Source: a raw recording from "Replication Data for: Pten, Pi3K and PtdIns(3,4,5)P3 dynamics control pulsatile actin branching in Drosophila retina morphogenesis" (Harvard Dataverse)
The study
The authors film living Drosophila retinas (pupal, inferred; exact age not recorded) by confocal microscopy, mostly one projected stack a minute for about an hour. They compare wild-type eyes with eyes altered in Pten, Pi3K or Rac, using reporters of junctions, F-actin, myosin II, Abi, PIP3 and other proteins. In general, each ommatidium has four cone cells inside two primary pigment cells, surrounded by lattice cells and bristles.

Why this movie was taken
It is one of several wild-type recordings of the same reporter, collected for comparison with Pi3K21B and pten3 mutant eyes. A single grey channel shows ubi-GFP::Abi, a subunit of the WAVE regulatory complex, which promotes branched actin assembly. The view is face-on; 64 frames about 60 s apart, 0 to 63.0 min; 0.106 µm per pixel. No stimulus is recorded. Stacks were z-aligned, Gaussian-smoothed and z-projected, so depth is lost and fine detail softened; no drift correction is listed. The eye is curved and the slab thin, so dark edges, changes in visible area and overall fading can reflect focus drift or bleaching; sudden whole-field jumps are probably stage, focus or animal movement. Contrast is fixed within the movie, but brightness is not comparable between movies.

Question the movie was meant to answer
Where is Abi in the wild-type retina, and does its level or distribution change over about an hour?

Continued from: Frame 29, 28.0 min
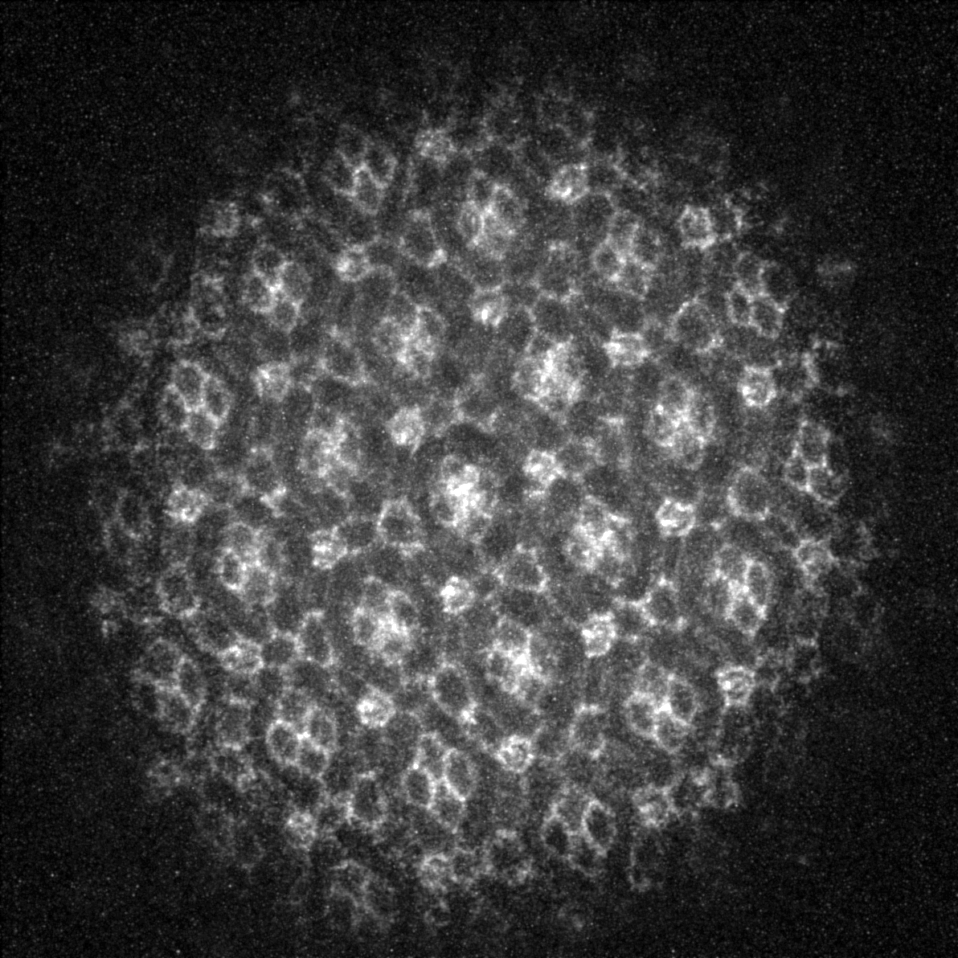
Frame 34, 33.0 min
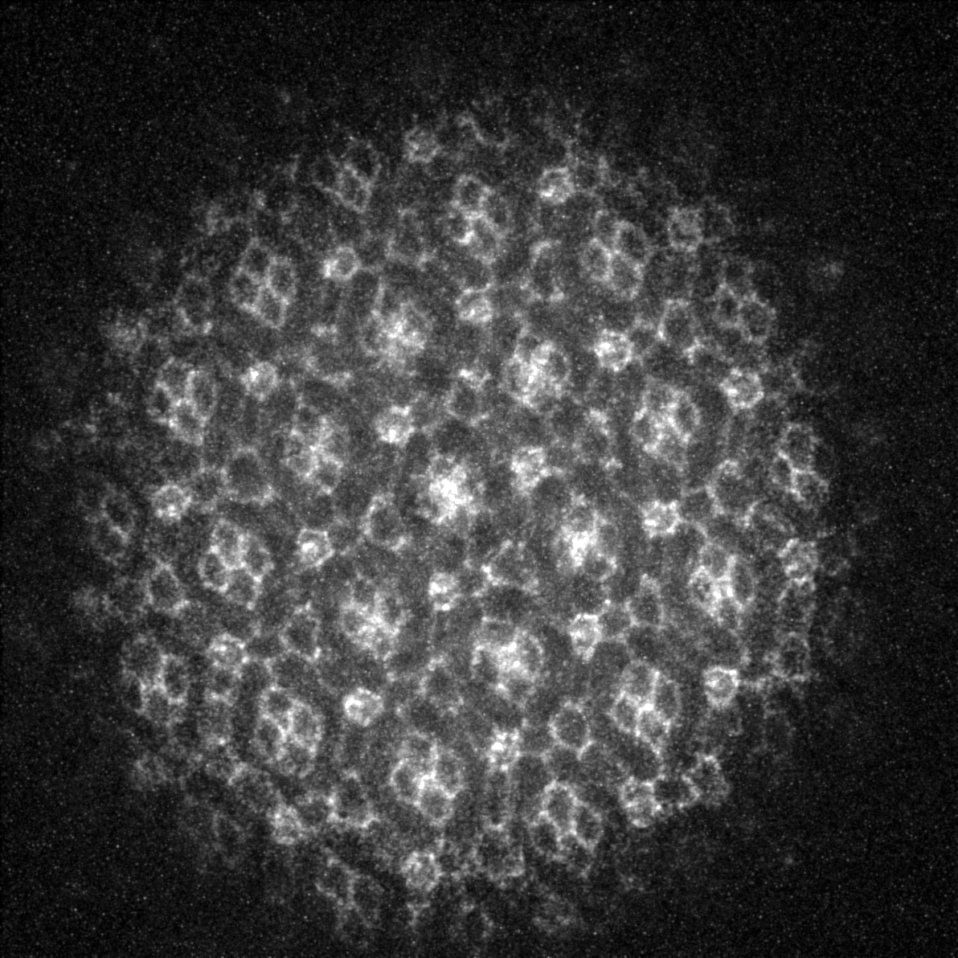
Abi keeps its cell-type pattern, high in the cone cells and probable bristle cells and low in the primary pigment cells, while the sampled depth goes on changing more gradually after the step at 28 min. The upper cone group separates into Abi-lined cells from about 31 min, and the lower-left inner group does so clearly by 33 min. Groups toward the upper left and lower right also gain definition. The visible area shrinks by only about 2%, but it slides about 1.4 µm across the tissue toward the lower side, so a slow roll of the eye, which brings upper ommatidia toward the apical rim, probably adds to a small further rise of the plane. Both explain the pattern better than synchronized WAVE recruitment. The innermost groups, probably still sampled below their junctions, keep Abi-rich cores.

Several lattice outlines become clearer too, as more apical sampling would predict. One lattice cell right of centre looks rounded and open at 30–32 min, then narrower at 33 min. Branched actin expanding its contacts before myosin II shortens them could produce such a pulse, but neither force is measured and depth is changing. The ommatidia drift together without visible neighbour exchange, and Abi shows no clear overall trend.

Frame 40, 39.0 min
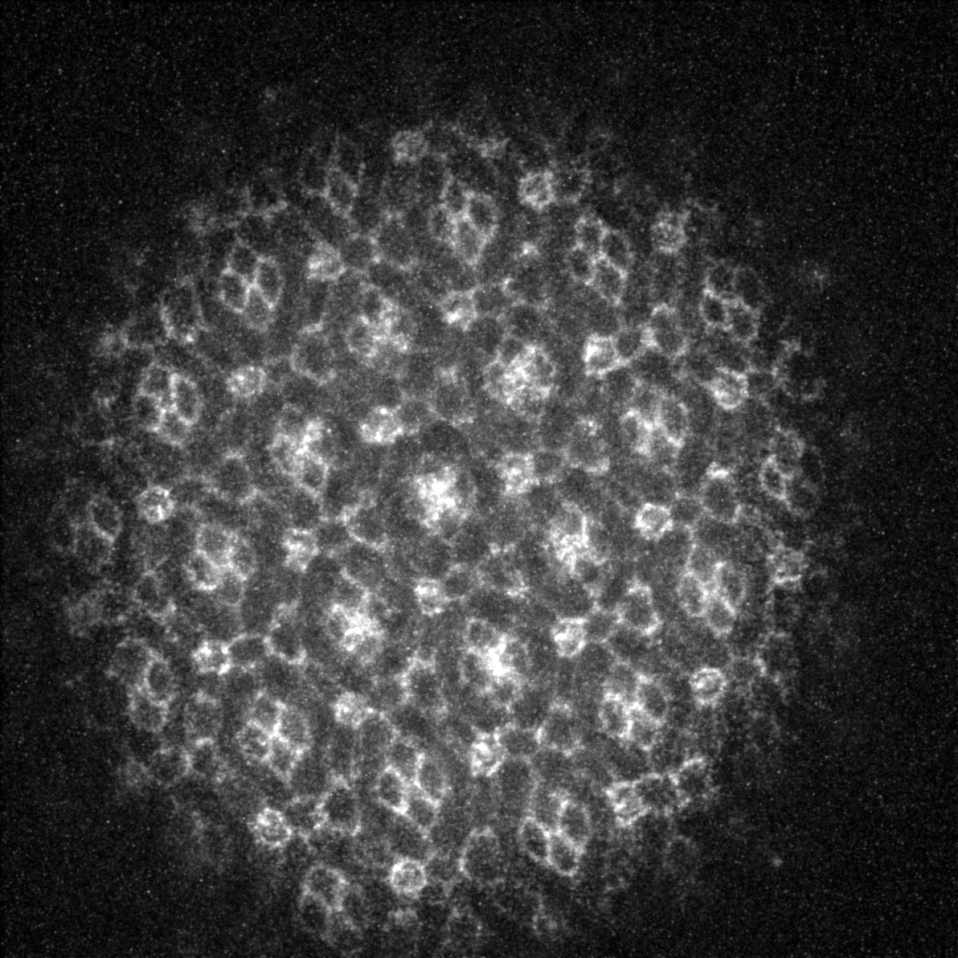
Abi keeps its cell-type pattern, high in the cone cells and probable bristle cells and low in the primary pigment cells, while the ommatidia drift together by about 1.5 µm without visible neighbour exchange.

The lower cone group blurs into a grainy patch at 35–36 min, then resolves again from 37 min, with Abi-lined contacts visible around its core by 39 min. WAVE complex could leave and rejoin cone membranes this fast, but neighbouring groups also soften briefly at 35 min, just as the visible part of the eye widens by about 2%, while the left inner group turns grainier and stays so. A slightly deeper plane remains likelier, and the inward advance of apical sampling seen at 33 min has not continued evenly. Central groups retain Abi-rich cores.

Probable bristle cells near the lower central groups change outline, a round ring flattening at 34 min for example, but their mean Abi stays within several percent, about the usual frame-to-frame scatter. The changing rings therefore probably reflect small shape or depth changes rather than local loss of Abi. Overall Abi shows no clear trend.

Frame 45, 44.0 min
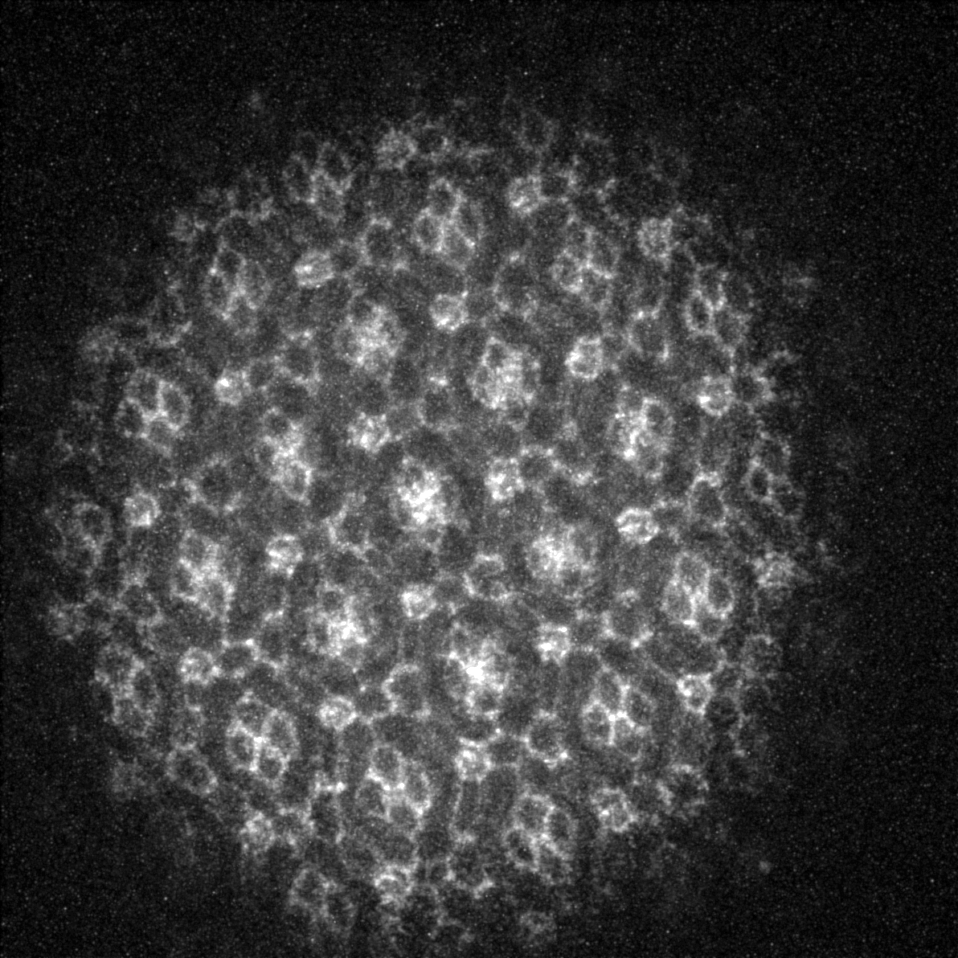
Abi keeps its division between cell types, concentrated in the cone cells and probable bristle cells and low in the primary pigment cells, and the ommatidia still show no neighbour exchange or clear overall Abi trend. The lower-right inner cone group resolves into four cells with strongly Abi-lined shared contacts by 42 min and stays that way, while the upper-left group, crisp at 39 min, softens. Mixed changes across the dome again favour shifting depth over coordinated WAVE recruitment. The lower group turns patchy at 40 min, resolves at 42–43 min and softens again, so its crispness at 39 min was not lasting.

The lattice cell beside the lower central cone group opens into a clear, angular Abi outline by 41 min and remains open. Branched actin could be re-expanding its contacts, though another cross-section could look the same. Narrow, parallel Abi-lined edges between the lower ommatidia are probably long lattice cells, the future secondary pigment cells, seen along their sides.

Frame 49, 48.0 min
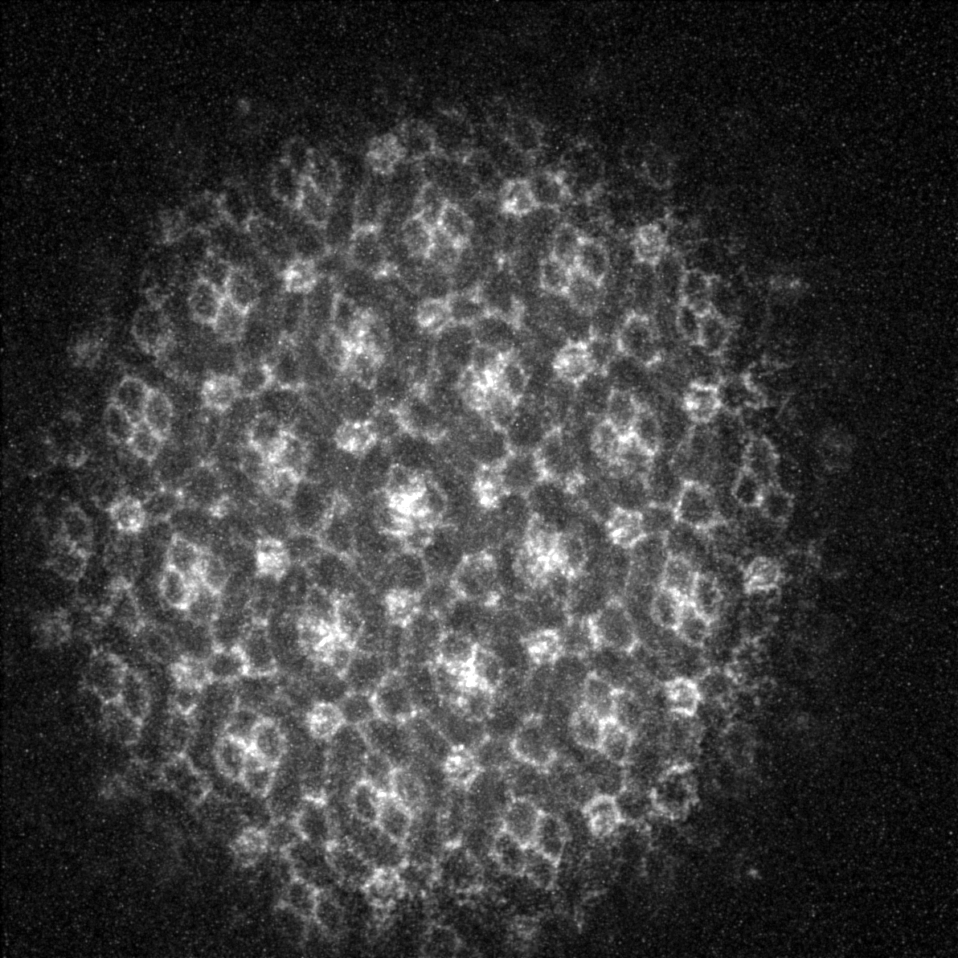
Abi keeps its cell-type pattern, high in the cone cells and probable bristle cells and low in the primary pigment cells, while the ommatidia shift together by about 1–2 µm without visible neighbour exchange. The inner cone group on the right, grainy at 44 min, shows Abi along its shared contacts from 45–46 min and keeps them through 48 min, whereas the lower-right group that was crisp at 44 min softens. These opposite changes again favour shifting depth over coordinated WAVE recruitment. Central groups retain Abi-rich cores.

Below the right-central cone group, one lattice cell gains a continuous, angular Abi outline by 46 min and holds it. The flattened probable bristle ring to its upper right becomes rounder over the same minutes. Branched actin re-expanding contacts against myosin II could reshape both, but they lie close together and change with the nearby cone group, so a shared change in sampled depth is at least as likely. Overall Abi shows no clear trend.

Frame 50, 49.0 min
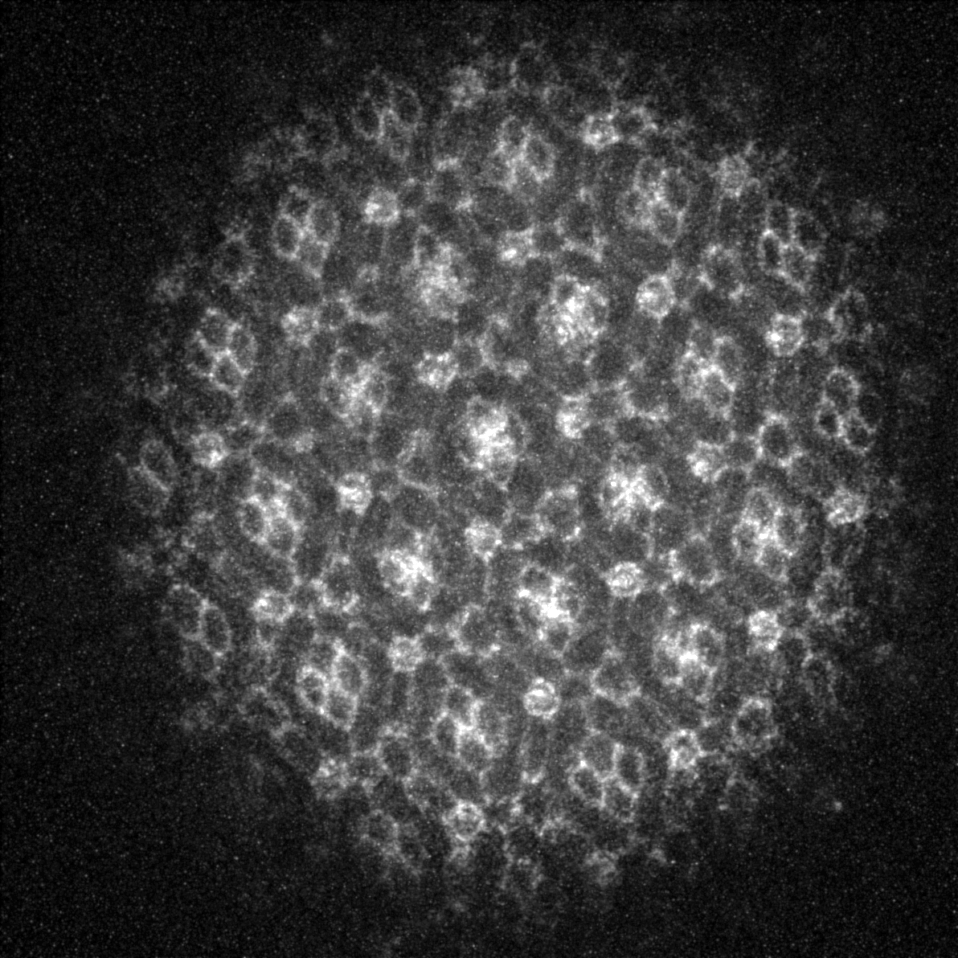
Nearly the whole retina moves together by roughly 11 µm in one minute, a larger jump than at 28 min, yet each ommatidium keeps the same neighbours and orientation. Cells exchanging junctions could not carry an intact lattice this far this fast, so stage or animal movement is much more likely. The same ommatidia remain near the visible edge, so the sampled dome has travelled with the tissue and its depth has changed only modestly.

Abi keeps its cell-type pattern, high in the cone cells and probable bristle cells and low in the primary pigment cells, with cone-group cores still brightest near the centre. Toward the lower left, one cone group shows sharper Abi-lined cells and the lattice cell above it a more complete outline, while the lower-right inner cone group becomes broader and grainier. Local WAVE recruitment could sharpen contacts, but opposite changes coinciding with the jump favour a slight tilt. Overall Abi shows no clear change.

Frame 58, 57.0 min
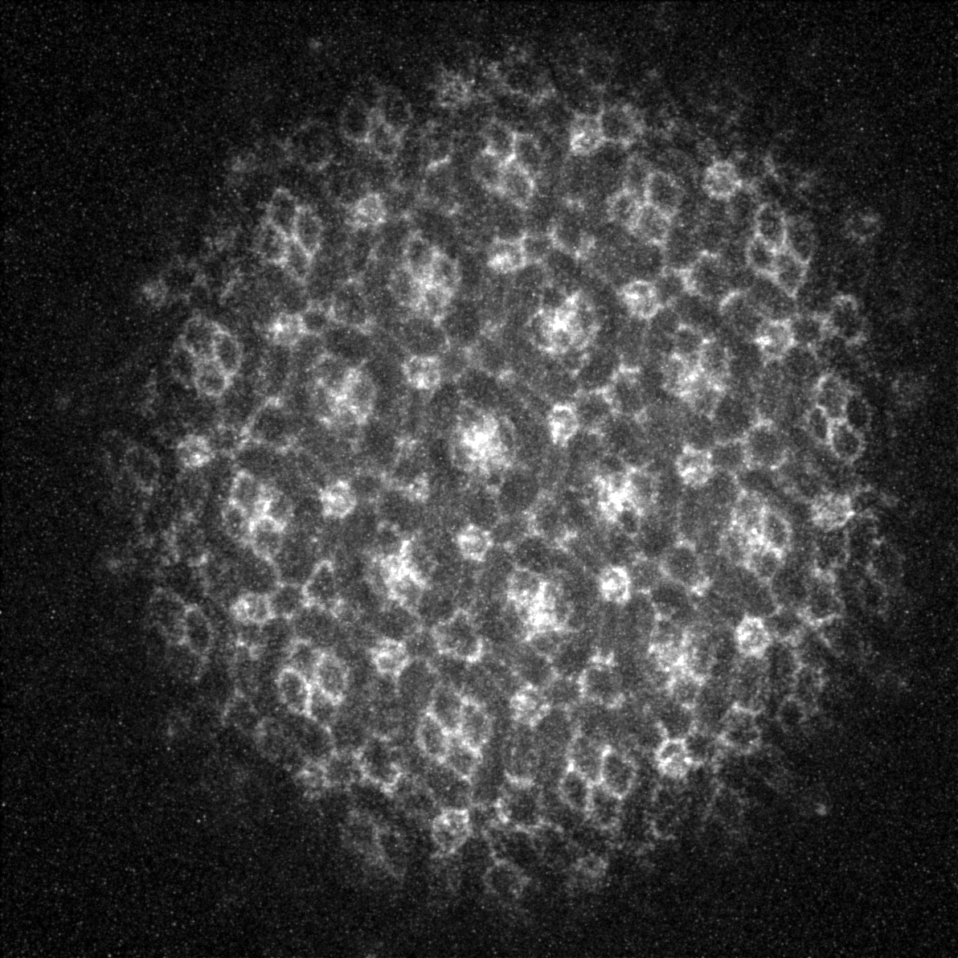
Abi keeps its cell-type pattern, high in the cone cells and probable bristle cells and low in the primary pigment cells. After the jump at 49 min the ommatidia drift only about 1–2 µm, without neighbour exchange or a clear change in overall Abi.

The lower-central cone group loses its partial outlines and consolidates into an Abi-rich core, and the left and right inner groups also turn grainier. Lattice outlines beside the central ommatidium, including an angular cell clear at 49 min, fade as well. Joint loss of outlines in cone and lattice cells is hard to explain by WAVE leaving one cell type's contacts. The upper-central and upper-left inner groups instead resolve into Abi-lined cells. The visible area stays the same size to within about 1% but slides roughly 1 µm across the tissue toward the right, so a slight roll of the eye fits better than deeper sampling everywhere.

Toward the lower left, one lattice cell's Abi outline is rounded until 55 min and triangular by 57 min. Myosin-driven shortening of one contact could do this, but so could a different cross-section.

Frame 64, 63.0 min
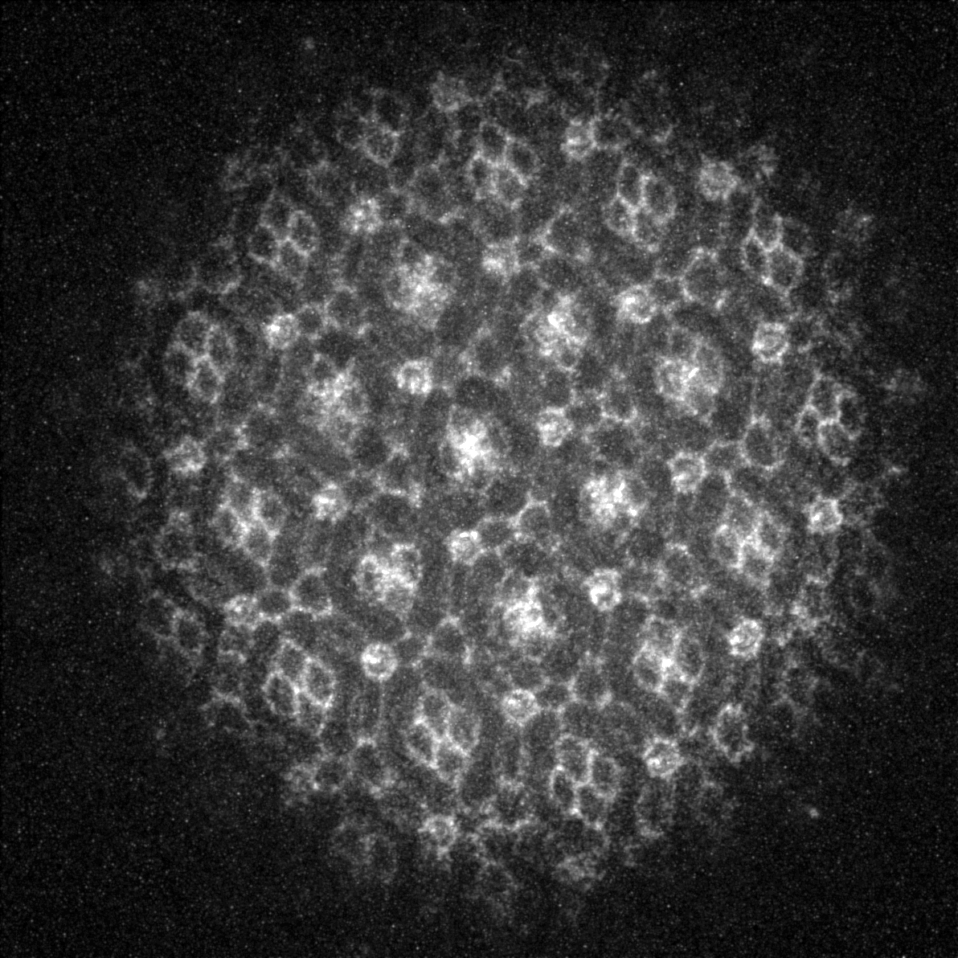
Abi ends the hour where it began, high in the cone cells and probable bristle cells and low in the primary pigment cells. The ommatidia drift together by about 1 µm without neighbour exchange. The lower-right inner cone group shows Abi along its shared contacts at 59 min, turns grainy at 60 min, then resolves from 61 min onward, and the right inner group sharpens too. The upper-left inner group instead loses its outlines and gathers into a grainy, Abi-rich core. A tilt sampling apical contacts on the right explains this better than WAVE complex joining some cone contacts while leaving others.

Near the centre, an angular lattice-cell outline beside a bristle becomes clear by 61–62 min and persists. Branched actin could be re-expanding its contacts, but a depth change could also reveal it.

The wild-type baseline is therefore a stable cell-type distribution with no clear trend in level. Local Abi pulses remain possible, but this recording cannot separate them from changing depth.

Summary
In the wild-type pupal retina, Abi is available to the WAVE complex, which, when activated, promotes branched actin that can help cell contacts expand against myosin II. Throughout 0–63 min, Abi is strongest in the cone cells and probable bristle cells, fainter along lattice-cell outlines and lowest in the primary pigment cells. Ommatidia keep their neighbours despite whole-tissue jumps at 28 min (about 6 µm) and 49 min (about 11 µm), which are probably stage or animal movement.

Cone groups near the eye's margin show Abi along the contacts of four separate cells, while central groups show grainy, Abi-rich cores. Groups between them switch, and the switching follows what is being sampled. The visible part of the eye widens slowly, then shrinks within one minute at 8 min (about 14%) and at 28 min (about 12%); at both steps marginal groups fade while groups farther in resolve. Between 8 and 39 min it also slides roughly 9 µm across the tissue toward the lower side, as if the eye were slowly rolling. Two other wild-type recordings agree: as their visible area shrinks by 40–50%, most central cone groups lose their cores and resolve into outlines. Changing depth on a domed eye is therefore likelier than coordinated WAVE recruitment. Some lattice cells appear to change shape within minutes, but depth could explain this too.

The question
The movie answers this partly. It clearly shows where Abi is enriched: the frames at 0, 15, 28, 44 and 63 min all show strong signal in cone groups and probable bristle cells, weaker lattice outlines and dim primary pigment cells. The distribution is stable. In displayed brightness, cone signal ends within about 1% of its start and varies by several percent between, and the central region ends about 4% lower. Changes this small cannot be separated from focus and bleaching, so there is no evidence of a real trend in level.

It does not settle whether Abi pulses at individual contacts, because cone and lattice outlines come and go with sampled depth. Nor can one wild-type recording, without a junction or actin marker, show Abi's activity or the effect of PI3K signalling.

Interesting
1. Central cone groups keep Abi-rich cores from 0 to 63 min. Abi may be concentrated on crowded membranes below the junctions, or in cytoplasm or vesicles. The pattern is clear, and the other wild-type recordings make a deeper position likely without showing which compartment. Unprojected stacks with junction and membrane markers would locate it.

2. Probable bristle cells stay Abi-rich while primary pigment cells stay dim, despite a broadly active promoter. This could mean cell-specific recruitment or stability, or simply more membrane per area. I am confident of the contrast, less so of cell identity and cause. Bristle markers, a ubi-driven membrane control and endogenously tagged Abi would test this.

3. Some lattice cells gain or change Abi outlines within minutes, such as the tapered cell that grows tall by 24 min and looks short and round by 27 min. This could be branched actin countering myosin II; my confidence is low. Faster, depth-resolved imaging of Abi with junctions, F-actin and myosin II, plus acute Arp2/3 inhibition, would test it.

